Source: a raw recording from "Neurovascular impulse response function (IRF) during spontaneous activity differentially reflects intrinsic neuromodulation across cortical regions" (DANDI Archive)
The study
The authors use widefield imaging of the dorsal cortex in awake, head-fixed mice to compare spontaneous neuronal calcium, neuromodulator release and haemoglobin changes, while pupil size, whisking and body movement track arousal.

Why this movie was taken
It is one of many resting-state recordings, collected to relate neuronal activity to blood signals across arousal levels; it was not chosen for what it shows. Female Thy1-jRGECO1a mouse Thy1_332, with GRAB-NE sensor and EEG electrodes; windows over both hemispheres, anterior up (the picture may be rotated or mirrored). Left: population neuronal calcium (jRGECO1a). Middle: norepinephrine (GRAB-NE). Right: total haemoglobin (blood volume). Brighter means above each pixel's clip median, so only relative change is visible; contrast is fixed per panel. Single cells are not resolved. Excerpt of 54 s, 181 frames, 0.3 s apart; in the middle and right panels every second frame is interpolated. Fluorescence was corrected for haemoglobin absorption, but vessel artefacts can remain; motion and bleaching were not corrected. No stimulus. Separately recorded behaviour: pupil about 20% of eye diameter until about 22 s, then widening to about 60% by 38 s; whisking and movement increase from about 26 s. No spatial scale.

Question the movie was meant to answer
How do calcium, norepinephrine and blood volume vary over time and across cortex during spontaneous changes in arousal, and how are they related?

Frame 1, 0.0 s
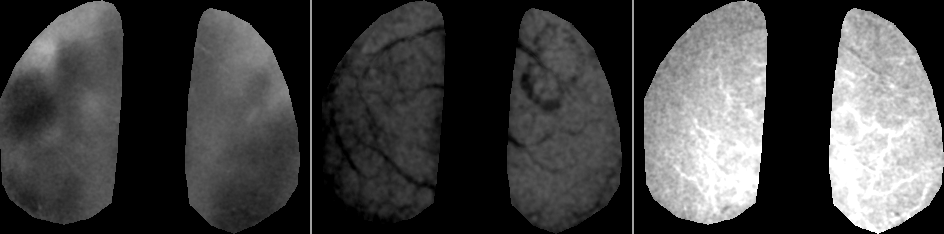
The dorsal cortex of an awake, head-fixed mouse is being read through three linked parts. Thy1-driven jRGECO1a reports pooled calcium in excitatory neurons, mostly pyramidal cells, and their processes. GRAB-NE reports norepinephrine, which locus coeruleus axons release across the whole cortex. Total haemoglobin reports local blood volume, set largely by the tone of pial and penetrating arterioles. In other work, active neurons dilate nearby arterioles over about a second, while norepinephrine tends to constrict them, partly through adrenergic receptors. With no stimulus, the recording probes how these influences combine as arousal drifts.

The cortex starts in a low-arousal state: the pupil is small, and GRAB-NE is uniformly dim in both hemispheres, suggesting little locus coeruleus output relative to the rest of the clip. Neuronal activity is regional, with an active anterolateral patch beside a quieter lateral one in one hemisphere and only a weak counterpart opposite. Blood volume is already high, most strongly in posterior and medial cortex, where branching surface vessels stand out; these are probably dilated arterioles. Calcium there is not correspondingly raised, so low noradrenergic tone may be keeping the vessels relaxed, although a delayed response to earlier activity is also possible. The small pupil alone cannot distinguish drowsiness from sleep.

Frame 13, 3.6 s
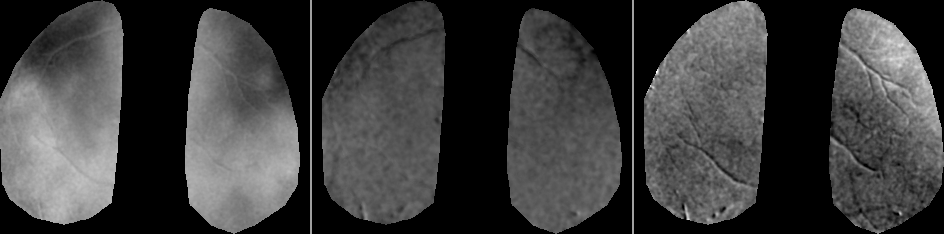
The cortex stays in a low-arousal state, with large, mostly bilateral waves of excitatory activity. Calcium rises in both anterolateral regions at 0.6 s, shifts to medial cortex by 1.8 s and falls widely by 3.0 s. Both lateral territories then burst at 3.3 s, and at 3.6 s activity surges through posterior cortex while anterior cortex quiets. Such slow alternation probably reflects populations moving together between depolarized and silent states, as in drowsiness or NREM sleep, but calcium alone cannot settle which.

Blood volume falls by about 2 µM within 1.2 s, then partly refills medially at 2.4 s, shortly after the medial calcium rise. One hemisphere's anterolateral blood volume is already raised at 2.4 s and stays high to 3.6 s, after calcium there flared at 0.6 s. This order fits neurovascular coupling with a delay of roughly one to two seconds. GRAB-NE swings the opposite way, gaining about 1.5% as the vessels empty by 1.8 s, losing it as they refill, and rising again by 3.6 s. Falling noradrenergic tone and the delayed neuronal response therefore both remain possible causes of the initial dilation. Absorption alone probably explains little of this: in another mouse, a norepinephrine-insensitive sensor changed by only about 0.2% per µM. Paired dark and bright vessel edges suggest slight motion, which could move both signals.

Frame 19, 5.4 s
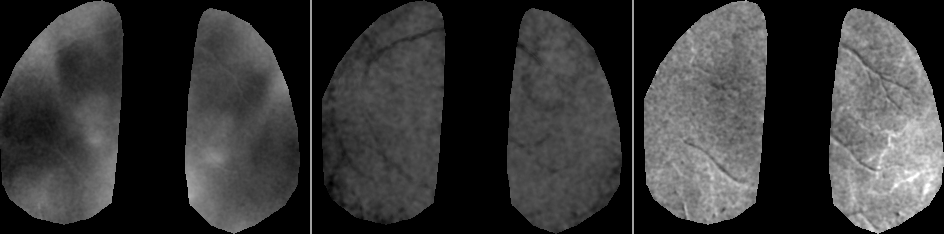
Excitatory populations keep switching on and off regionally, each burst lasting only about 0.3 to 0.6 s. After the posterior surge, calcium flares in both anterior cortices at 3.9 s and fades by 4.2 s. It then builds posterolaterally at 4.8 s and peaks farther forward in both lateral cortices at 5.1 s, before the lateral patches fall quiet at 5.4 s. The forward shift suggests a travelling wave, though sequential activation of neighbouring areas would look similar at this sampling. The bilateral symmetry probably reflects callosal or shared thalamic drive.

Posterior blood volume, lowest around 3.6 to 3.9 s, recovers from 4.5 s, and by 5.1 to 5.4 s fine branching vessels stand out posteriorly, mainly in one hemisphere. This trails the posterior calcium surge by 1 to 2 s, again fitting delayed arteriolar dilation that smooths rapid bursts. GRAB-NE drifts slightly lower as the vessels fill; norepinephrine may be falling, permitting dilation, but its darkening vessel outlines point at least partly to residual haemoglobin absorption.

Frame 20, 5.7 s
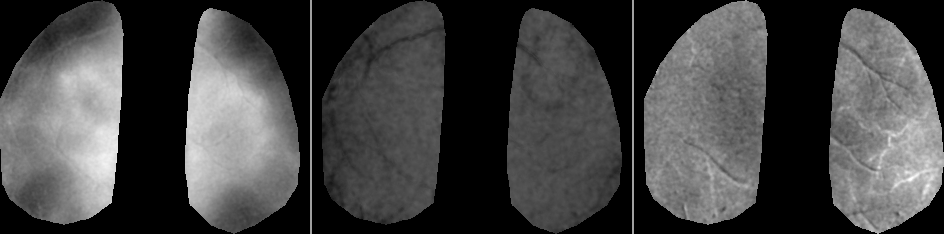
Excitatory populations across medial and central cortex switch on together in both hemispheres, one of the broadest activations so far. Within 0.3 s jRGECO1a calcium rises from weak medial patches to a surge strongest along the posterior midline, and the lateral cortex that had just fallen quiet recovers to an intermediate level. Meanwhile the anterolateral margins and a posterior patch on each side quiet down, so this is a redistribution of activity rather than a uniform cortical upstate. The medial patches may have seeded the surge, but it filled in too fast at this sampling to separate spread from near-simultaneous recruitment by shared thalamic or callosal input.

GRAB-NE stays low and flat, so a detectable norepinephrine rise did not accompany this surge. Blood volume barely changes: the posterior vessels of one hemisphere stay bright, while medial cortex shows no matching increase. That is expected if arterioles respond about a second later, though frame interpolation limits the timing.

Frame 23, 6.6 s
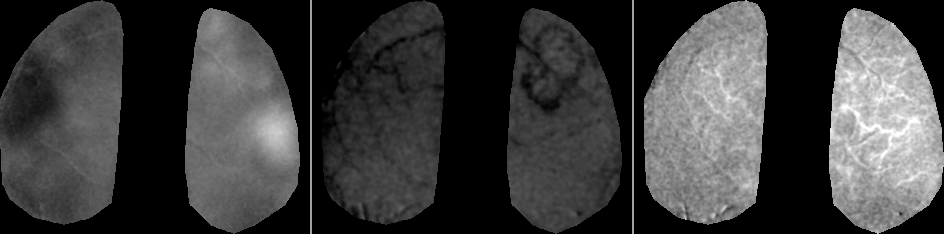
The widespread excitatory surge shuts off, and arterioles probably dilate in its wake. Medial and central jRGECO1a calcium has already fallen at 6.0 s and is low in both hemispheres by 6.3 s. Blood volume moves the opposite way: the previously low medial cortex of one hemisphere fills and branching vessels brighten on both sides, most strongly at 6.6 s. This lag of roughly 0.6 to 0.9 s, over much of the territory that surged, supports the delayed response predicted at 5.7 s, though interpolation blurs its onset.

Activity then becomes lopsided: at 6.6 s a lateral patch bursts in one hemisphere while lateral cortex opposite falls deeply quiet. Callosal or shared thalamic drive therefore does not keep the hemispheres locked together; local circuits probably switch state independently.

GRAB-NE shows no rise. Its darker vessel outlines and sharp anterior loops emerge as vessels fill, so they are more likely residual haemoglobin absorption or slight motion than local norepinephrine loss.

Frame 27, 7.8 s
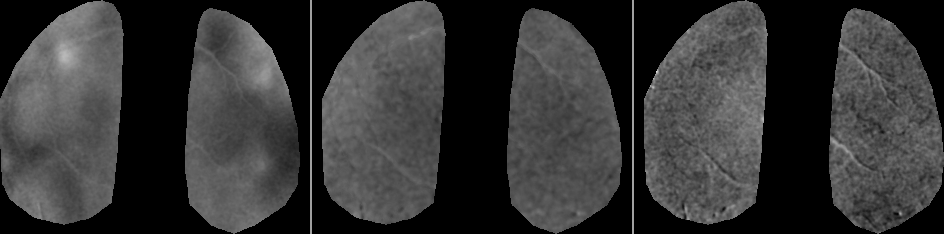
The arterioles that dilated after the 5.7 s surge return toward a narrower state, probably by constricting, and blood volume drops across both hemispheres. The branching vessels fade from 6.9 s, and by 7.8 s their segments are darker than the surrounding tissue, so the fall passes below their usual level. Only medial cortex of one hemisphere stays relatively full, possibly because its neurons fired strongly at 7.2 s. Lateral bursts at 6.6 and 7.5 s in the other hemisphere bring no visible local refilling by 7.8 s, so local excitatory activity alone does not explain blood volume.

GRAB-NE brightens slightly and diffusely from about 7.2 s. A small norepinephrine rise could reinforce constriction, but the fall began no later than this rise, and the dark vessel outlines vanish as the vessels empty, which again points to residual absorption.

Excitatory activity keeps hopping between medial, lateral and anterior populations every 0.3 s or so, often asymmetrically, so the low-arousal pattern persists.

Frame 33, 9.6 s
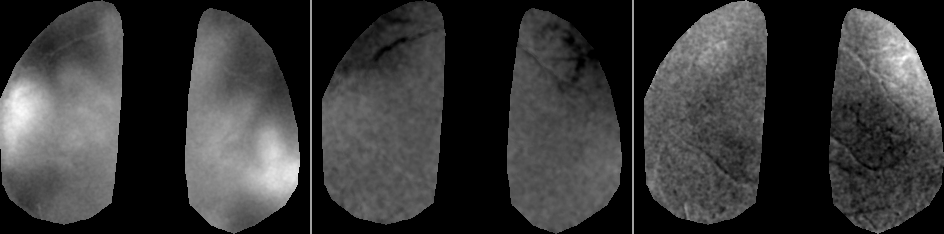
Excitatory activity sweeps from anterior to posterolateral cortex in both hemispheres, and blood volume seems to follow with a delay. jRGECO1a calcium flares anteriorly on both sides at 8.4 to 8.7 s, repeating an anterolateral burst at 7.8 s, while lateral cortex is deeply quiet. It then appears farther laterally at 9.0 s, reaches posterior and lateral cortex at 9.3 s and peaks in both lateral territories at 9.6 s as anterior cortex falls silent. This could be a travelling wave or sequential recruitment of neighbouring areas.

Anterolateral blood volume has risen fully by 9.0 s, 0.6 s after the start of the flare and 1.2 s after the earlier burst, and it stays high at 9.6 s when the local neurons have gone quiet. Arterioles there are therefore probably dilating in delayed response, to one or both bursts. The rise is about 1.5 µM in one hemisphere and 0.6 µM in the other despite bilateral calcium, so vascular gain or starting tone may differ. Posterior and medial blood volume falls meanwhile, plausibly reflecting the preceding lull there; the posterolateral burst is too recent to have refilled it.

GRAB-NE shows no broad surge. Its anterior darkening sharply outlines vessels as they fill, which favours residual haemoglobin absorption over local norepinephrine loss.

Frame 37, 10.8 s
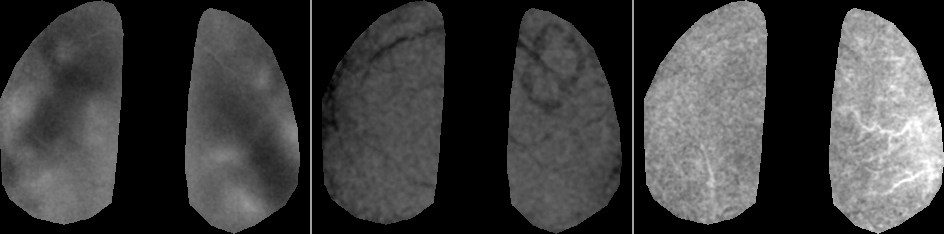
Arterioles in posterolateral cortex probably dilate, giving the delayed refill expected after the 9.6 s excitatory burst. In the more reactive hemisphere, blood volume lifts along the lateral side by 9.9 to 10.2 s. Branching vessels then emerge from the lateral margin and are brightest at 10.8 s, when medial tissue has also refilled. They are probably middle cerebral artery branches, with dilation perhaps conducted along their walls. The lag is about 0.6 to 1.2 s, blurred by interpolation. The opposite hemisphere fills more diffusely despite a comparable burst, so vascular responsiveness again looks unequal.

Excitatory populations keep alternating: anterior cortex shuts off bilaterally at 10.2 s, both lateral territories burst at 10.5 s and subside by 10.8 s. This second burst came too late to start the dilation.

GRAB-NE dims slightly and broadly. Lower norepinephrine could permit dilation, but its dark vessel outlines, now clearer along one lateral margin, still suggest residual haemoglobin absorption.

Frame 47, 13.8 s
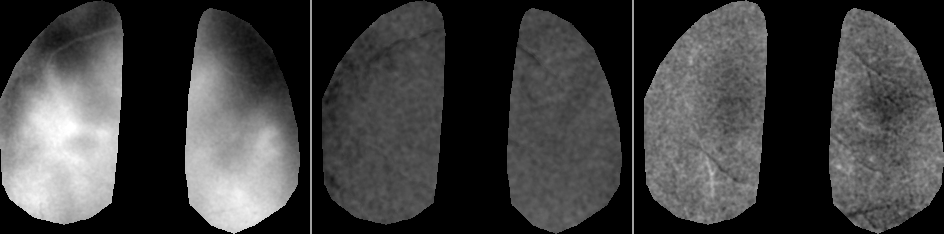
Posterior and central excitatory populations build one of the strongest, longest activations so far while blood volume there is still low. Focal bursts begin laterally in both hemispheres at 11.4 to 11.7 s, and only one hemisphere's burst expands strongly toward medial cortex at 12.3 s. jRGECO1a calcium then rises posteromedially on both sides at 12.9 s and extends into central cortex by 13.8 s, while anterior cortex is deeply quiet. This forward spread over about 0.9 s suggests recruitment of neighbouring areas, probably through local or shared thalamic drive.

Medial and posterior arterioles probably constrict back after the earlier dilation. Blood volume there falls by 12.3 s, while lateral margins stay fuller until about 12.9 s, plausibly a delayed response to the lateral bursts. The posterior surge may be too recent to have driven refilling.

GRAB-NE lifts slightly from its 11.4 s low, but its dark outlines fade as anterior vessels empty, so reduced haemoglobin absorption remains as plausible as norepinephrine release.

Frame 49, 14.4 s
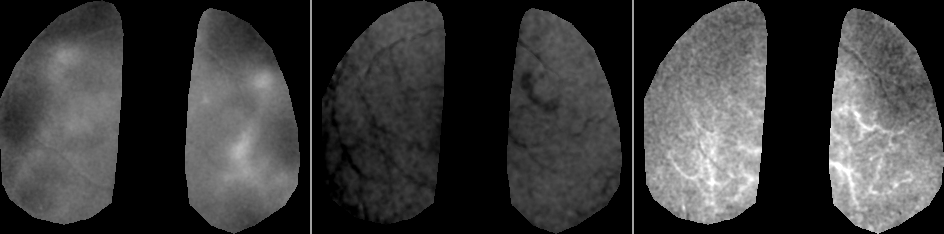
Arterioles across posterior and medial cortex probably dilate, delivering the refill expected after the large excitatory surge. Their branching networks brighten between 13.8 and 14.4 s in both hemispheres, up to about 1.5 s after posteromedial calcium began rising; 14.1 s is probably interpolated, so the exact onset is uncertain. In one hemisphere anterolateral blood volume stays low, next to bright medial branches. Its neurons were deeply quiet at 13.8 to 14.1 s, so the refill respects the surge's territory there. A thin oblique vessel stays dark among the filling branches and may be a vein, which would not dilate actively this quickly.

The surge itself collapses. jRGECO1a calcium falls widely by 14.1 s, with lateral cortex going silent, and by 14.4 s small anterolateral patches flare on both sides. Populations are therefore resuming local bursts.

GRAB-NE dims slightly, with dark outlines returning as vessels fill, which strengthens the case for residual absorption. The anterior dark loop does not clearly match the bright branches, so slight motion may contribute.

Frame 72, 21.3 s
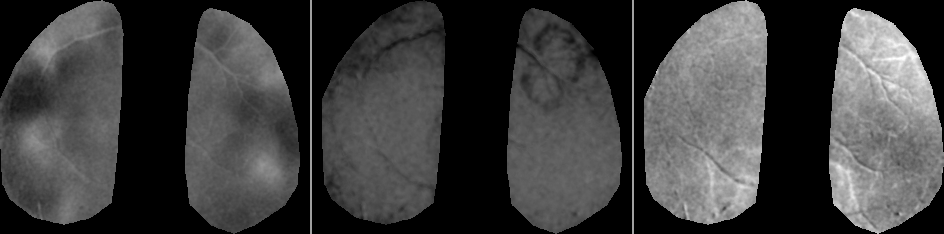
The cortex remains in its low-noradrenergic, strongly patchy state right up to the start of pupil widening. GRAB-NE keeps swinging by 1 to 2% every few seconds; it lifts at 17.4 s and again at 19.2 s, but each time returns to its usual low range, by 18.6 and by 20.4 to 21.0 s. No lasting rise in locus coeruleus output is therefore evident. The 19.2 s lift coincides with emptied vessels, and the swings may include motion.

Excitatory populations still alternate. Lateral territories burst at 15.0 s and very strongly at 16.2 and 16.8 s, with near-silence between these last two, and they are quiet again by 18.0 s. Anterolateral cortex flares at 18.9 s, and anterior and medial cortex is broadly active at 19.8 s. By 20.1 to 21.3 s the regional contrasts look milder, perhaps a lull or the first sign of a changing state, but patches persist.

Blood volume still follows with about a one-second delay. The refill from the 13.8 s surge peaks at 15.0 s, at over 2 µM posteromedially, and has drained by 16.8 s. Lateral cortex is fuller at 17.4 to 18.0 s, anterior branches fill at 19.8 to 20.1 s after the anterolateral flare, mainly in the more reactive hemisphere, and both hemispheres refill at 21.0 s, 1.2 s after the broad activation. Neuronally driven dilation is thus fully operating at low arousal.

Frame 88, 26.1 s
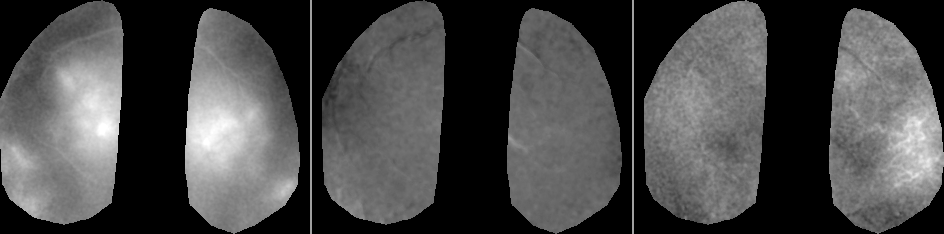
Excitatory populations go from a lull to a strong bilateral surge just as whisking and movement begin to increase. jRGECO1a calcium is low and fairly even at 22.2 to 22.8 s, with a brief anterolateral flare at 23.1 s and only modest patches through 24.6 s, so regional contrast is milder than at low arousal for several seconds. One lateral territory then bursts strongly at 25.2 s, and medial and central cortex light up in both hemispheres by 25.8 to 26.1 s. Sensorimotor drive at movement onset could explain this, but similar surges occurred earlier at low arousal.

Arterioles probably constrict at first, as blood volume drops by more than 1 µM across both hemispheres between 21.0 and 22.2 s. Later, branching vessels fill laterally at 26.1 s, 0.9 s after that territory's burst, in the more reactive hemisphere. Medial cortex stays emptier, so its surge is probably too recent to have dilated its vessels.

GRAB-NE dips at 24.6 s, then climbs by almost 2% to reach, by 26.1 s, the highest level so far. Blood volume does not fall over this climb, so it is not explained by emptying vessels. Norepinephrine is probably beginning to rise with the early pupil widening, although this step is no larger than some earlier swings.

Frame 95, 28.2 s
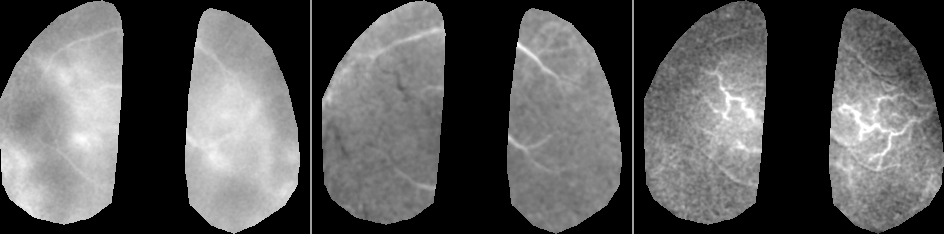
Arterioles across medial and central cortex probably dilate strongly, in the delayed response expected after the 26.1 s excitatory surge. In the more reactive hemisphere, one branching trunk, probably arterial, brightens from the filled lateral territory toward the midline between 26.1 and 26.7 s. By 27.6 s a matching medial tree stands out opposite, so both hemispheres now respond clearly. Conducted dilation or the medial surge itself could recruit these vessels. Lateral and anterior blood volume meanwhile falls, leaving dilation centred on the active territory.

The surge does not end as the earlier ones did. Medial calcium has stayed high for over 2 s and flares in one hemisphere at 27.6 s, and by 28.2 s the activity has spread over nearly all of both hemispheres, where its mean is still climbing while regional contrast softens. This suggests a shift in cortical state rather than another brief burst.

GRAB-NE steps up by nearly 2% between 27.6 and 28.2 s, even over filled medial cortex, so norepinephrine is probably rising with movement. The anterior vessels had already emptied by 27.6 s, before this step, so it did not start their constriction. The bright oblique vessels, probably veins, are darker in blood volume, implicating absorption or motion there.

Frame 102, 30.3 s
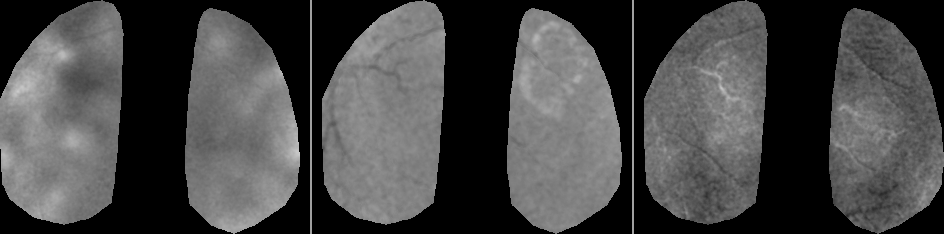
Blood volume drains across the cortex although excitatory activity is still at its highest so far, while local coupling appears to survive. Mean calcium stays near its peak until 29.1 s, with one hemisphere's anteromedial cortex peaking at 28.8 to 29.1 s behind a sharp lateral border. Yet the medial arterial trees fade in both hemispheres from 28.8 s, and blood volume falls by about 0.7 µM overall. The fall is not uniform: the medial branches beside the most active territory stay relatively full at 30.3 s while lateral and anterior cortex empties. Neuronal activity thus still shapes where blood goes, as a broader influence lowers the general level. Norepinephrine-driven constriction is a plausible cause, though recovery from the earlier strong dilation would look similar.

GRAB-NE holds its raised level diffusely across tissue, consistent with continuing norepinephrine release. Its oblique vessels switch from bright to dark, partly mirrored in calcium, so those outlines probably reflect motion or absorption.

The surge collapses by 30.0 s, and at 30.3 s lateral patches flank quiet anteromedial cortex. Even so, mean calcium remains 2 to 3% above its low-arousal level and regional contrast is only about two thirds of what it was, so the softer, more even pattern outlasts the surge.

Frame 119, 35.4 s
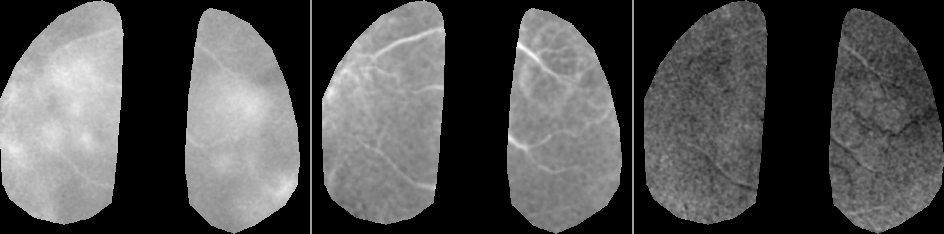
The cortex probably enters a more aroused state, as its excitatory populations move from a lull to broad bilateral activation. jRGECO1a calcium is low laterally from 31.2 to 33.6 s, with one lateral territory deeply quiet at 33.0 s. Posterolateral patches return by 33.6 s, calcium lifts almost everywhere by 34.5 s, and by 35.4 s it is high across both hemispheres with only mild local contrast. This coincides with pupil widening and movement, so ascending arousal and sensorimotor drive are likely causes.

Blood volume swings across both hemispheres, partly refilling at 32.1 and 34.5 s and falling at 33.0 and 35.4 s. The 34.5 s refill follows a neuronal lull, so delayed coupling alone explains it poorly.

GRAB-NE swings oppositely and is brightest at 35.4 s. Norepinephrine-driven constriction fits, but reduced absorption would also brighten the sensor as vessels empty, and its bright vessel outlines are suspect. Paired vessel edges in blood volume also suggest motion, so norepinephrine's share remains uncertain.

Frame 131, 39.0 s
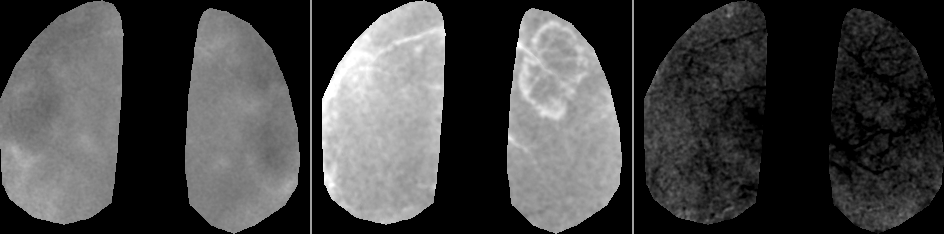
Norepinephrine probably approaches a high plateau as the pupil nears full dilation, and cortical vessels empty widely. GRAB-NE climbs unevenly from 35.4 s to about 3.6% at 37.2 s, sags at 37.8 s and is at 3.8%, its highest so far, at 39.0 s. Blood volume swings the opposite way within the same 0.6 s sample, and by 39.0 s branching vessels stand out as emptied in both hemispheres. Constriction by released norepinephrine should trail the sensor, so the brief, simultaneous swings more likely share a cause such as motion or blood pressure, while the slower, sustained rise is the better candidate for release. Fluorescence of a norepinephrine-insensitive sensor in another mouse also rises with the pupil, so even that rise may be partly inflated.

Broad excitatory activity peaks at 36.0 s, yet no comparable refill follows by 38.4 s, so noradrenergic constriction or another global vascular influence is probably outweighing neuronally driven dilation.

Calcium falls to about 1% by 38.1 s. One sharply bordered lateral territory, quiet at 36.0 s, bursts alone at 38.4 s and is quiet again at 39.0 s; it could be whisker cortex. The broad activation was therefore transient, but the calcium it leaves stays 3 to 4% above the low-arousal level with about half the regional contrast, so the aroused pattern persists beneath it.

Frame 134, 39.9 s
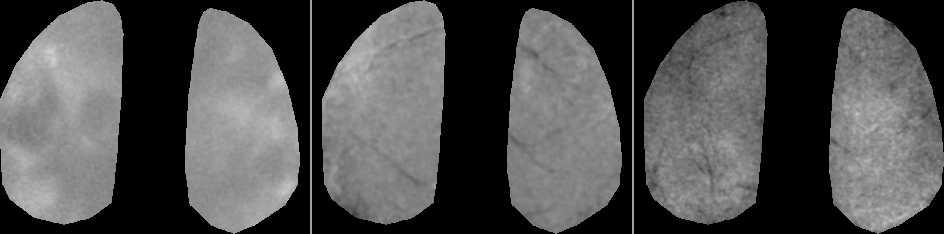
Cortical blood volume rebounds across both hemispheres, probably too abruptly and broadly for arteriolar dilation alone. It gains about 1.4 µM between 39.0 and 39.6 s, most fully in central and posterior cortex of one hemisphere. Tissue and fine branches have recovered at 39.6 s while oblique trunks, probably veins, stay dark until they fade by 39.9 s. That order fits arterial refilling, but the lateral burst at 38.4 s was too local to explain it all. A movement-linked shift in blood pressure or the brain itself probably contributes, since dark vessels briefly appear in the calcium signal too.

GRAB-NE falls just as fast, by about 2.5%, and its anterior loop fades. In brain slices the sensor took over 10 s to decay by half after applied norepinephrine (PMC10272411), although clearance in vivo may be faster. Part of the 39.0 s peak was therefore probably motion or another optical change rather than release. The signal still remains about 3% above its low-arousal level, so the slower rise survives.

Excitatory populations regroup: central and anterolateral patches flare at 39.3 to 39.6 s, then calcium rises broadly by 39.9 s, leaving one lateral territory quiet.

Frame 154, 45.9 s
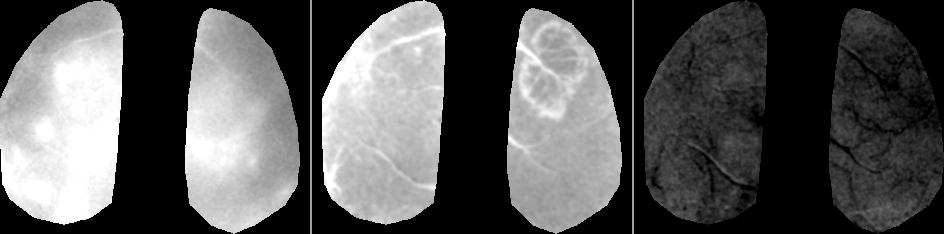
Excitatory populations erupt into the strongest activation so far, over a cortex whose vessels had already emptied. After an even lull near 41.4 to 42.0 s, jRGECO1a calcium bursts laterally and posterolaterally at 42.9 to 43.8 s and builds into a broad activation at 44.1 to 44.4 s, which narrows to anterolateral cortex in both hemispheres by 45.0 s. By 45.9 s it surges across medial and posterior cortex, far more strongly in one hemisphere, so blood absorption alone cannot explain it.

Blood volume cycles about every 2 s, full at 40.2, 42.0 and 44.4 s and emptied at 41.4 and 43.2 s. It is deeply depleted again by 45.6 s, before the surge begins, so the surge did not cause the emptying. One lateral branching tree, probably middle cerebral artery, darkens at 42.9 s, nearly vanishes around 44.7 s and stands out darkest at 45.9 s, fitting repeated constriction. The 44.4 s refill could partly answer the lateral bursts; the surge is too recent to judge its delayed dilation. Oblique vessels flip dark and bright, suggesting movement.

GRAB-NE stays raised at 44.4 s, at about 2.6%, although the vessels have refilled. This supports sustained norepinephrine release that could favour constriction. Its extra brightening at 45.9 s comes with depleted vessels and movement, so part of it may not be release.

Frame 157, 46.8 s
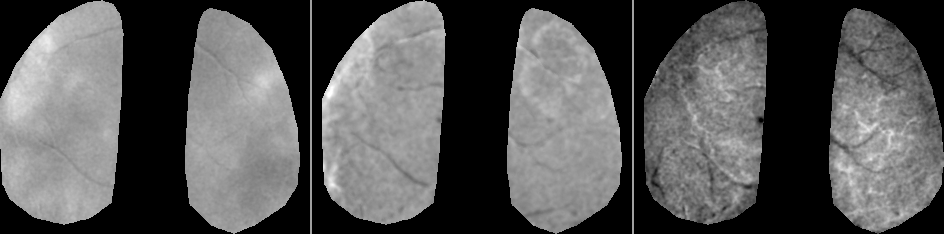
Arterioles across medial, central and posterior cortex probably dilate after the large excitatory surge, so delayed coupling still operates despite high arousal. Blood volume is lowest at 46.2 s and has rebounded by about 1.7 µM at 46.8 s, 0.9 s after the surge; interpolation hides the onset. In one hemisphere, the branching tree that was most depleted turns bright while the oblique trunks stay dark, which fits arteries filling before veins. Anterior and lateral margins fill less, roughly respecting the surge's medial and posterior territory. Yet filling is at least as strong in the hemisphere with weaker calcium, and a similar rebound at 39.6 s followed no such surge. A movement-linked pressure or tissue shift may therefore contribute to its overall size, while the pattern favours local coupling.

The surge contracts to medial and posterior cortex, mainly in one hemisphere, at 46.2 s and fades by 46.8 s, leaving anterolateral patches active on both sides.

GRAB-NE peaks at 46.2 s and loses nearly 3% as vessels fill, their outlines turning dark. The sensor usually releases norepinephrine more slowly than this, so the peak itself was probably inflated by motion or other optical changes, leaving a raised level of about 2.6% that could still reflect release.

